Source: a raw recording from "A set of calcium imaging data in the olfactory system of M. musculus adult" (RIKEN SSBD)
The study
Two-photon GCaMP imaging in living mice of sensory neurons, their axon terminals in olfactory bulb glomeruli, and mitral/tufted cells, comparing activity during nasal airflow and during odors at several dilutions.

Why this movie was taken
It is one of a series pairing benzaldehyde or valeraldehyde with periodic or continuous airflow; at least two recordings share this caption. Here: benzaldehyde 1:100 (from the label 'Bz100') with periodic airflow, one artificial sniff per 0.6 s (inferred). The cells are mitral/tufted, probably dendrites in glomeruli (inferred). GCaMP variant and mouse genotype are not given. Both panels show the same 509 x 24 µm strip. Top, gray: fluorescence, lightly smoothed. Bottom: dF/F against the 47-52 s mean; black no change, red +30%, yellow +80%, white +150% or more, blue -25%, cyan -50%. There are 207 frames, 0.106 s apart, each the mean of 3 scans, covering 47.0-68.8 s of a 76 s recording. Odor onset, about 54 s, is inferred from sampled trials of the series; its end is unknown. There are no breathing traces. Motion and bleaching are uncorrected, the detector offset is not subtracted, and the 4 µm blur hides fine detail.

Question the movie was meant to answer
Does calcium signal in this strip change during the sniff cycles and around the inferred odor time, and if so where and when?

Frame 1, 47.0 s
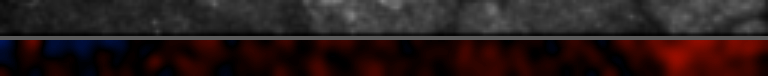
Mitral and tufted cells, the output neurons of the olfactory bulb, probably fill this strip with their apical dendrites. Each cell normally sends one such tuft into a single glomerulus, where axons of sensory neurons sharing one odorant receptor release glutamate onto it (PMC2727791). The resulting depolarization and spikes let calcium into the tuft, and GCaMP brightens; periglomerular and short-axon interneurons limit that drive. In other work, airflow without odor also drives sensory neurons, at least partly through mechanosensation (PMC7378796), so glomeruli can follow sniffing without odor. The experiment asks how benzaldehyde adds to, or disrupts, activity paced by a 0.6 s artificial sniff.

No odor is expected yet, with onset inferred at about 54 s. The dendrites form brighter, textured patches separated by dimmer gaps, perhaps neighboring glomeruli with periglomerular space between them, though resting brightness also depends on GCaMP expression. Most of the tissue sits near its pre-odor mean, but the patch at one end is about 13% above it as a block. That tuft may be near the peak of an airflow-driven calcium transient; one frame cannot separate this from spontaneous activity, slow drift or tissue motion. Scattered small deviations in the dimmest tissue are within what noise would give.

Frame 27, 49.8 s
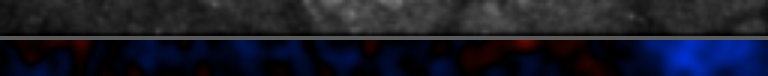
The mitral/tufted tuft at the end of the strip is loading and clearing calcium once per artificial sniff, before any odor is expected. The whole patch peaks about 13% above its pre-odor mean near 47.0, 47.6, 48.2, 48.8 and 49.3 s and falls about 13% below it in between, ending low at 49.8 s. Because that mean averages over peaks and troughs, the low phase probably marks calcium clearance between bursts of input rather than inhibition below true rest.

Slow drift, which I left open earlier, cannot explain these reversals. They repeat every 0.6 s, and the same tuft is flat when this strip is recorded under continuous airflow, so airflow pulses, rather than breathing or heartbeat, set the rhythm, probably through airflow-sensitive sensory axons. The small outer corner beyond a dark seam cycles with it by about 10% each way. The adjacent patch follows more weakly, by about 8% nearest the brightest patch and 4% nearer the end tuft, while the brightest patch barely moves (3%), so airflow coupling is graded between glomeruli. The tissue stays in register through the cycle, which argues against motion.

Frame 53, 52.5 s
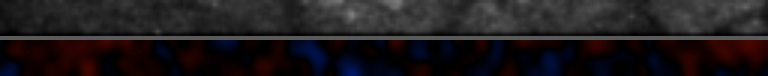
The end tuft keeps cycling its calcium with each airflow pulse, and its neighbors swing with it. From its trough at 49.8 s it peaks near 50.0, 50.6, 51.2, 51.8 and 52.4 s, each time about 10 to 16% above its mean, with lows about 12 to 15% below it in between. The 0.6 s spacing is seen directly and neither the height nor the depth of the swings grows, so nothing accumulates from one sniff to the next: each puff probably evokes a brief burst of glutamate release that the dendrites clear before the next.

The neighboring patch rises with it at 51.1 s and dips at 51.6 and 52.1 s by about 7 to 8%; the brightest patch follows only faintly, by about 3%. They all peak within about 0.05 s of one another, so before odor the strip shares one airflow phase with graded strength, probably reflecting different mechanical sensitivity or airflow access of the receptor neurons. Nothing exceeds the earlier range, as expected before odor.

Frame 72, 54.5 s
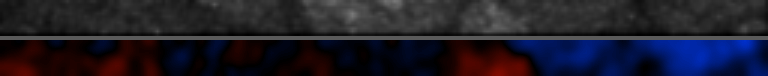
The end tuft continues its fast airflow rhythm: its calcium is high at 53.6 s, low at 53.9, high at 54.2 and low again at 54.5, swinging about 12% above and 14% below its mean, as before.

Around the inferred odor time, a new split appears. At 53.9 and 54.2 s the adjacent territory dips and rises as a unit with the end tuft, but at 54.5 s the part beside the brightest patch rises about 10% above its mean while the rest falls along a sharp oblique border. This rise comes when its own airflow cycle should be at a trough. What I called one adjacent tuft is therefore probably two glomeruli with different inputs. The rising tuft may be receiving its first benzaldehyde-driven glutamate. The falling part is no lower than in earlier sniff troughs, so nothing yet points to inhibition there. A focal shift is less likely to give opposite signs across such a border, but one frame cannot establish an odor response.

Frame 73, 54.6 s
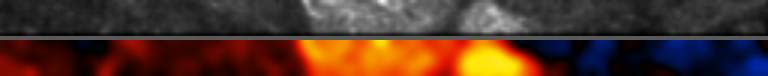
The mitral/tufted dendrites of two glomeruli are now taking up calcium in what is almost certainly the benzaldehyde response. In about 0.1 s the brightest patch, which barely followed airflow before, jumps from its pre-odor mean to about +50 to 60%. The small tuft beside it, already rising, climbs from about +10% to about +80%. Both exceed anything the sniff drive produced, which strengthens the odor reading I held back from.

The small tuft led by about one frame, perhaps because its receptor neurons reach threshold sooner. The brightest patch rises almost as a unit up to a sharp edge, as expected if many receptor axons release glutamate together. Gap junctions couple mitral and tufted cells in other work (PMC12637039) and could help synchronize it. A weaker seam separates the two, supporting separate glomeruli.

The end tuft is still about 6% below its mean, climbing out of its airflow trough on schedule, so it shows no odor excitation yet. The dim tissue on the other side rises about 10%, possibly from weak input or out-of-focus light.

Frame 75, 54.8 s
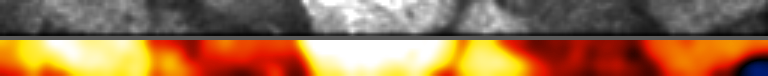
Benzaldehyde drive is spreading glomerulus by glomerulus, within a single artificial sniff. The brightest tuft keeps loading calcium, from about +55% to near +150%, while the small leading tuft levels off just above +100%, as its glutamate input peaks or interneuron inhibition curbs it. On the far side, a rounded tuft that was nearly invisible at rest stays near +10% until 54.7 s, then exceeds +100% by 54.8 s. So the dim tissue I credited with weak input or out-of-focus light contains a separate, strongly driven glomerulus. Its later onset probably reflects lower receptor sensitivity; in other work, glomeruli activated by the same odorant differ in onset latency (PMC8059884).

The end tuft climbs from about −6% to +33% and then +50%, about three times its airflow peaks. The same tuft responds as strongly to benzaldehyde under continuous airflow, so odor, not only the sniff peak due now, drives it. Its outer corner stays about 10% below its mean behind a curved border although its airflow peak is due, suggesting a separate glomerulus that benzaldehyde suppresses. The territory between the small and end tufts rises only about 20%, so recruitment remains selective.

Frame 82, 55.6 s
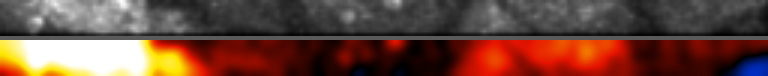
Benzaldehyde now drives these mitral/tufted tufts at different phases of the sniff, and the most strongly recruited tuft drops out. The brightest tuft stays near +150% through 54.9 s, then clears its calcium steadily to about its pre-odor mean by 55.6 s, missing the second sniff while its neighbors fire again. Sensory axons adapting at this strong odor, or interneuron inhibition of release and of the tuft, could explain this; calcium alone cannot separate them.

The small tuft falls to about +50% by 55.0 s and is back above +100% at 55.3 s, so its leveling off was a sniff peak rather than a sustained brake. The end tuft follows in phase, between roughly +10% and +50%, above its earlier range, which makes an added odor contribution likelier. The far rounded tuft peaks later, near 54.9 and again by 55.6 s, and the territory beside the end tuft now shares that late phase. These opposing phases argue against motion and probably reflect different input latencies.

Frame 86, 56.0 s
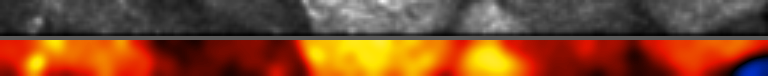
The mitral/tufted dendrites of the brightest tuft fire again after missing a sniff, so their silence was a skipped cycle rather than the lasting dropout I implied. The tuft stays at or slightly below its pre-odor mean through 55.8 s, barely stirs at 55.9, then jumps to about +80% by 56.0, filling as a unit up to its old sharp border.

The small tuft and end tuft rise earlier, by 55.8 s, keeping the sniff rhythm. The brightest tuft therefore lags the small tuft by about 0.2 s, against 0.1 s at odor onset. Sustained axon adaptation alone now fits poorly; probably interneuron inhibition or depressed glutamate release outlasted one sniff, then eased enough for a delayed burst.

The far rounded tuft clears from above +150% to about +40%, and the territory beside the end tuft also ebbs, preserving their late phase. The end tuft's outer corner remains below its mean.

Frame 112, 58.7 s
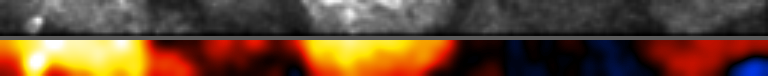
The benzaldehyde response is becoming less even across glomeruli, with one tuft weakening steadily while others keep their drive. The small tuft's mitral/tufted dendrites peak lower with every sniff: about +80% at 56.4 s, +64% at 57.1, +56% at 57.7 and +41% at 58.3, reaching baseline between. The end tuft holds its peaks near +45%, and the far rounded tuft keeps reaching about +145%, close to the display limit. Bleaching should not spare neighbors this way. Falling glutamate release, through receptor-axon adaptation or presynaptic inhibition, is more likely; in other work, glutamate input to mitral/tufted cells can adapt, hold or grow over successive inhalations (PMC8059884).

The brightest tuft does neither: its peaks run +140% at 56.2 s, +92%, +83%, +128% at 58.0 and +88% at 58.7. After its missed sniff it fires on every cycle, with uneven strength and no lasting decline.

The far tuft peaks at 57.4 s as the end tuft empties, so their opposing phases persist. The territory beside the end tuft still crests with the far tuft, but its peaks shrink from about +34% to +13% and its troughs reach its mean. The end tuft's outer corner stays about 15 to 20% below its mean, so its suppression lasts.

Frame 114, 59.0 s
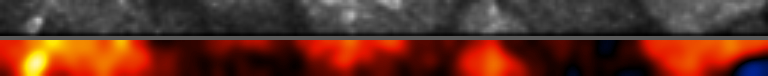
Two groups of mitral/tufted tufts exchange phases within one artificial sniff, one loading calcium as the other clears it. The small tuft jumps from near its pre-odor mean to about +32% by 58.9 s and then nearly levels off near +35%, while the end tuft climbs from about +20% to +40%. These dendrites are probably receiving the next sniff's glutamate. The small tuft peaked near +41% one sniff earlier, so its decline continues.

The brightest tuft, which lagged the small one by about 0.2 s, now falls from about +65% to +20% as the small one rises. Its clearance phase thus aligns with the far tuft, which drops from about +100% to +47%. Later input or more prolonged firing could explain this.

A compact structure, about 6 to 8 µm across, at the far tuft's outer edge stays near +105%. It may be a small soma or thick dendrite, whose larger volume per membrane area slows calcium clearance; longer firing is an alternative.

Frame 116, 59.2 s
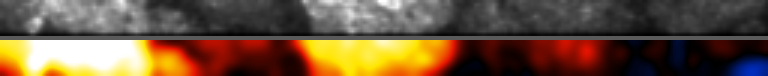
The late group of mitral/tufted tufts now takes its turn, loading calcium as the early group empties. The far tuft goes from about +47% to +64% at 59.1 s and then +140% at 59.2, near the display limit, while the brightest tuft goes from about +20% to +30% and then +80%. Loading this steep, most of it within 0.1 s, fits a synchronous burst of glutamate; the smaller first step is what a frame straddling the start of the rise would give. The two fire almost together despite the gap between them, so similar input latency is likelier than spread through the tissue.

The small and end tufts fall from about +35 to 40% to near their means, probably as the sniff's drive ends and calcium is pumped out. The brightest tuft peaks about 0.3 s after the small one and does not skip this cycle.

Part of the territory beside the small tuft rises with the late group, to about +14% overall, so its weak late-phase drive continues. The end tuft's outer corner stays about 15% below its mean, supporting separate tissue that the odor suppresses.

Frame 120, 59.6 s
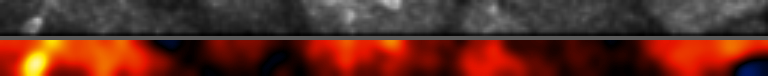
Calcium drive passes back to the early group, completing the exchange within one artificial sniff. The end tuft's mitral/tufted dendrites empty to about −3% at 59.3 s, jump to roughly +32% by 59.4 and reach about +50% at 59.5, 0.6 s after their last high. The small tuft reaches about +32% at 59.5 s, so the end tuft leads it by a frame at most, and the two probably share one early input phase.

The end tuft's trough-to-peak swing is now about 50 points, nearly twice the 26 it showed before odor. Benzaldehyde therefore adds to its airflow drive, and under continuous airflow this tuft still follows the odor cycle, so odor alone suffices.

The far and brightest tufts clear calcium more slowly than they loaded it, falling over about 0.4 s to +40% and +22%, as extrusion and GCaMP's slow decay would produce. The compact structure declines gradually, losing about a third of its signal while the far tuft loses over two thirds; its apparent hold near +150% is largely the top of the display range. That favors slow clearance from a thicker compartment, though longer firing could add to it.

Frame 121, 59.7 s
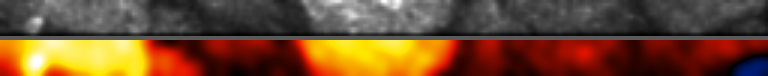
The late group of mitral/tufted tufts fires again on the next artificial sniff. The far tuft's dendrites load calcium from about +40% to +97%, and the brightest tuft's from about +22% to +69%. Both rise in the same frame up to their old sharp borders, about 0.5 s after their last jump. That fits a 0.6 s sniff at this sampling and again points to matched input latency.

The early group empties meanwhile, the end tuft from about +34% to +14% and the small tuft from +26% to +12%, as its glutamate drive probably ends. Because the end tuft clears this quickly, GCaMP decay alone is a weaker explanation for the late tufts' slow fall; their firing may last longer.

The compact structure rises again with the far tuft, so it probably shares that tuft's input and simply empties more slowly between sniffs. The end tuft's outer corner still stays below its mean.

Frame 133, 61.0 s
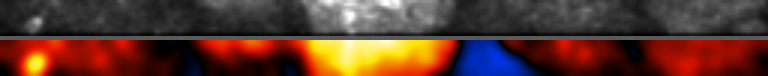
The mitral/tufted tufts follow one more artificial sniff, then the benzaldehyde volleys stop. The end and small tufts peak near 60.1 s, at about +43% and +22%, while the far and brightest tufts empty; the late pair then reload to about +135% and +120% by 60.5 s. That is the far tuft's tenth burst. In a repeat trial its response begins one sniff later and also ends after ten bursts, so the odor has probably just been withdrawn after about 6 s.

The end tuft empties to about −15% at 60.7 to 60.8 s and recovers to +20% by 61.0, roughly 0.15 s behind its pre-odor schedule. Its outer corner, held below its mean during odor, rises to about +15% at 60.8 s, when its pre-odor rhythm would peak. Airflow pulses therefore seem to continue, and release of the corner from odor-linked suppression supports separate tissue. The small tuft sinks to about −17%, below its pre-odor troughs, probably from depressed glutamate release or inhibition.

The far tuft clears to about +20%, but the brightest declines slowly, to about +80%, as if its input outlasts this last burst. The compact structure stays near +90% as the far tuft empties, again pointing to slow clearance.

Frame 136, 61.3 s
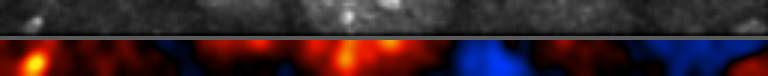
Benzaldehyde-driven activity is subsiding across the mitral/tufted tufts, and no odor-driven tuft fires a coordinated burst. The brightest tuft's dendrites clear from about +80% to +25% in 0.3 s, a pace like their earlier falls. Their slower decline just before therefore probably reflected continued input rather than slow passive clearance. Two compact spots inside it stay nearer +50%, perhaps thick dendrites that empty slowly.

The end tuft falls from about +20% to −10%, the size of its ordinary airflow swing before odor, so it has lost its benzaldehyde drive but probably not its airflow drive. The far tuft fades without reloading, and the small tuft stays near −18%, probably from lingering inhibition or depressed glutamate release.

The far tuft's compact structure remains near +75%, its steady decline without reloading favoring slow clearance. The end tuft's outer corner rises to about +17% as that tuft falls: the two peaked together before odor, and the corner now runs ahead of the end tuft in the sniff cycle.

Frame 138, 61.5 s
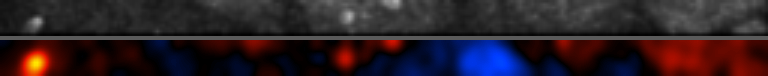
The end tuft's mitral/tufted dendrites take up calcium again while the odor-driven tufts stay quiet, so airflow input persists without effective benzaldehyde drive. This tuft climbs from about −10% through its pre-odor mean to about +16% by 61.5 s, 0.5 to 0.6 s after its last peak at 61.0 s and as high as its pre-odor peaks. Its peaks now fall about 0.1 s later than the pre-odor schedule predicts, perhaps because glutamate release recovers slowly after the odor.

The small tuft, formerly its partner in the early group, stays near −22%. Odor ending with lingering inhibition or depressed glutamate release fits this better than lost airflow, which the end tuft rules out.

The brightest tuft finishes clearing to about its mean, and its two compact spots fall to about +20%. The far tuft's compact structure declines only slowly, to about +70%, so unusually slow clearance sets it apart. The end tuft's outer corner peaks near +20% at 61.4 s and is already falling as that tuft rises, a shift in timing rather than simple opposition.

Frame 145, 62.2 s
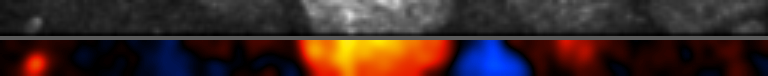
The brightest tuft's mitral/tufted dendrites fire a clear burst by themselves, so this glomerulus has not gone silent with the others. After resting near its pre-odor mean through 62.0 s, this tuft jumps to about +25% at 62.1 s and +50% at 62.2, with its core near +70%, filling up to its old border. Its unchanged neighbors argue against a focal shift, and in the repeat trial a matching burst follows the last odor volley by the same 1.7 s or so.

The far tuft does not join; it gives only a faint rise, about +12%, near 61.8 s, so the pair's matched timing did not reflect obligatory shared drive. Under continuous airflow this tuft shows only a faint bump here, so the burst needs pulsed airflow. Residual benzaldehyde carried by the pulses to its receptor axons, or airflow-driven release as inhibition lifts, could explain it.

The end tuft stays near +15% until 61.6 s, dips to about −10% at 61.8 to 61.9 and recovers by 62.1, keeping the 0.6 s airflow rhythm. The small tuft remains near −20% throughout, probably still inhibited or poorly driven. The far tuft's compact structure ebbs to about +40%, favoring slow clearance over sustained firing.

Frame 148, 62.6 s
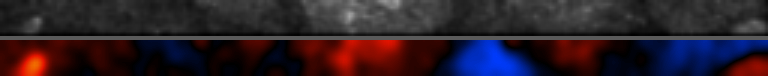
The brightest tuft's mitral/tufted dendrites clear their burst, so this was one brief volley rather than the return of the full odor response. Their calcium falls from about +50% to +42%, then +25%, and reaches roughly +12% by 62.6 s. This resembles earlier falls, as expected when glutamate input and firing stop and calcium is extruded, with GCaMP decay limiting the pace. The interior stays nearer +25% than the edges, perhaps where thicker dendrites empty slowly.

The end tuft dips to about −13% near 62.5 s, roughly 0.6 s after its last trough, keeping the airflow rhythm. Its outer corner rises to about +17% meanwhile, about 0.17 s ahead of the end tuft, as separate tissue with its own sniff timing would.

The far tuft rises only faintly, about +9%, near 62.4 to 62.5 s, 0.6 s after its previous faint rise, probably from residual sniff input. Its compact structure stops declining and edges up by about 10 points with it, so a little input rides on its slow clearance. The small tuft stays near −20%.

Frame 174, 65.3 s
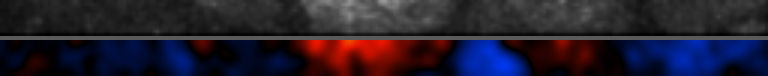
The brightest tuft's mitral/tufted dendrites now fire a weak volley on every artificial sniff while the rest of the odor response recedes. They peak near 62.9, 63.4, 64.1, 64.7 and 65.2 s, 0.5 to 0.6 s apart, at about +32, +12, +25, +18 and +16%, and empty to or just below their mean in between. These follow the end tuft by roughly 0.15 to 0.2 s, so this tuft keeps a late phase. The same tuft shows no such cycle under continuous airflow, so pulsed air paces it; residual benzaldehyde carried on each pulse, or an airflow response enhanced by the odor, could supply the drive.

The end tuft keeps its 0.6 s rhythm, but between about −13% and 0 to +5%, a smaller swing around a lower level than before odor. Its outer corner cycles higher, up to about +20%, so the odor leaves opposite offsets in the two. The small tuft eases from about −20% to around −15%.

The far tuft's compact structure sinks smoothly from about +35% to near its mean, again favoring slow clearance.

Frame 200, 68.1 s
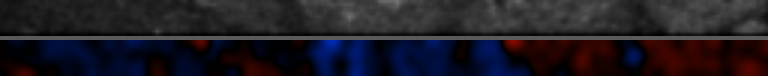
The end and brightest tufts both keep cycling calcium with each artificial sniff, the end tuft first. The end tuft's mitral/tufted dendrites swing between about −14% and +5 to +9%, with peaks every 0.6 s, close to but still below their pre-odor range. The brightest tuft follows about 0.2 s later, peaking at about +15, +17, +13 and +10% near 65.9, 66.5, 67.0 and 67.7 s and dipping about 5 to 7% below its mean between.

The late volley is therefore sniff-locked and slowly shrinking, as expected if residual benzaldehyde washes out or an odor-induced change in excitability fades; before odor this tuft barely followed sniffs and did so in phase with the end tuft. A focal shift is an unlikely source of the opposition, because the tissue hardly moves with the cycle.

The far tuft stays slightly below its mean without a clear rhythm. The small tuft is recovering its airflow response: its peaks climb from about −9% at 65.7 s to its mean at 67.5 s, which bleaching could not do.

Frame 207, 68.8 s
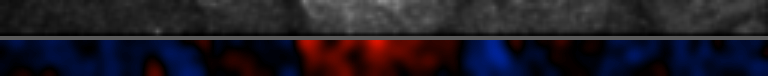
The mitral/tufted dendrites keep alternating with airflow in two groups as the record ends. The end tuft falls from about +6% at 68.1 s to −12% by 68.3, then climbs to about +11% by 68.6 and ebbs again, consistent with a 0.6 s sniff and near its pre-odor peaks. The brightest tuft peaks 0.2 to 0.3 s later, at only about +5% at 68.3 s and +9% at 68.8, and empties about 7% below its mean between.

The small tuft touches its mean at 68.6 s with the end tuft, after about −14% and before −9%, so it cycles with nearly its pre-odor swing around a slightly lowered level. Its depression after odor has largely recovered, which fits fading inhibition or recovering glutamate release rather than bleaching.

The far tuft stays slightly below its mean. The benzaldehyde response has thus ended there, while a faint late volley persists in the brightest tuft, through residual odor or altered airflow drive. Breathing-locked movement is an unlikely source, since neither tuft cycles in the same strip under continuous airflow, where breathing would still act.

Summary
Mitral/tufted apical tufts probably fill this strip. Sensory axons release glutamate onto each tuft within its glomerulus, and the resulting calcium entry brightens GCaMP. Before odor (47-54 s), the end tuft cycles every 0.6 s by about 13% each way, its outer corner by 10%, the small tuft by 8% and the brightest by 3%, all in phase. Around 54.5 s the small tuft rises; the brightest follows within about 0.1 s, and the end and nearly invisible far tufts by 54.8 s. Peaks reach about +50% in the end tuft, +100% in the small tuft and +140% or more, near the display limit, in the other two, while the corner is suppressed. Until about 60.5 s the tufts fire in two alternating groups: end and small early in each cycle, brightest and far about 0.3 s later. The small tuft's peaks decline steadily to about +22% while the end and far tufts hold. After the far tuft's tenth burst the response stops and the corner recovers at once. The small tuft drops to about −20% and recovers by 68 s. The brightest tuft bursts alone at 62.2 s and then gives a weak late volley on every sniff, shrinking to about +9% by 68.8 s.

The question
Yes, with stimulus times inferred. Sniff-cycle changes are clear before odor in the end tuft and corner, weaker in the small tuft. They are absent in the same strip under continuous airflow, so pulsed airflow, not breathing or drift, paces them. At 54.5-54.8 s calcium rises far above that range in the small, brightest, far and end tufts, and falls in the corner. The same tufts respond under continuous airflow and in a repeat that starts one sniff later; all three trials last ten cycles, so the odor probably ended near 60.6 s. The rhythm persists to the end of the record. Response sizes are lower bounds in the brightest and far tufts, because the display clips and the detector offset is not subtracted.

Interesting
1. Before odor all tufts share one airflow phase; during benzaldehyde they split into two groups about 0.3 s apart from the second cycle on. The split recurs under continuous airflow, so it belongs to the odor response. This could carry odor identity as timing. I am confident of the split, less of its cause: glomeruli given the same odorant differ in glutamate latency and duration in other work (PMC8059884). Repeat with several concentrations and receptor-axon imaging.

2. The brightest tuft misses its second cycle, then fires late (55.6-56.0 s), while its neighbors continue. The same gap appears in both other benzaldehyde trials of this strip, so it is reproducible. Depressed glutamate release or interneuron inhibition could outlast a cycle; in other work, suppressed mitral/tufted calcium usually accompanies suppressed glutamate (PMC8059884). Glutamate imaging, with GABA-B receptors on the axons blocked, would test this.

3. After odor, airflow responses are changed in opposite ways: the brightest tuft gains a late volley it lacked before, the small tuft is depressed for several seconds, and the end tuft and corner no longer peak together. The volley recurs in the repeat and is absent under continuous airflow, so it needs pulsed air. Residual odor carried by the pulses and a lasting circuit change remain open. Measure odor clearance with a photoionization detector and image the receptor axons after odor.

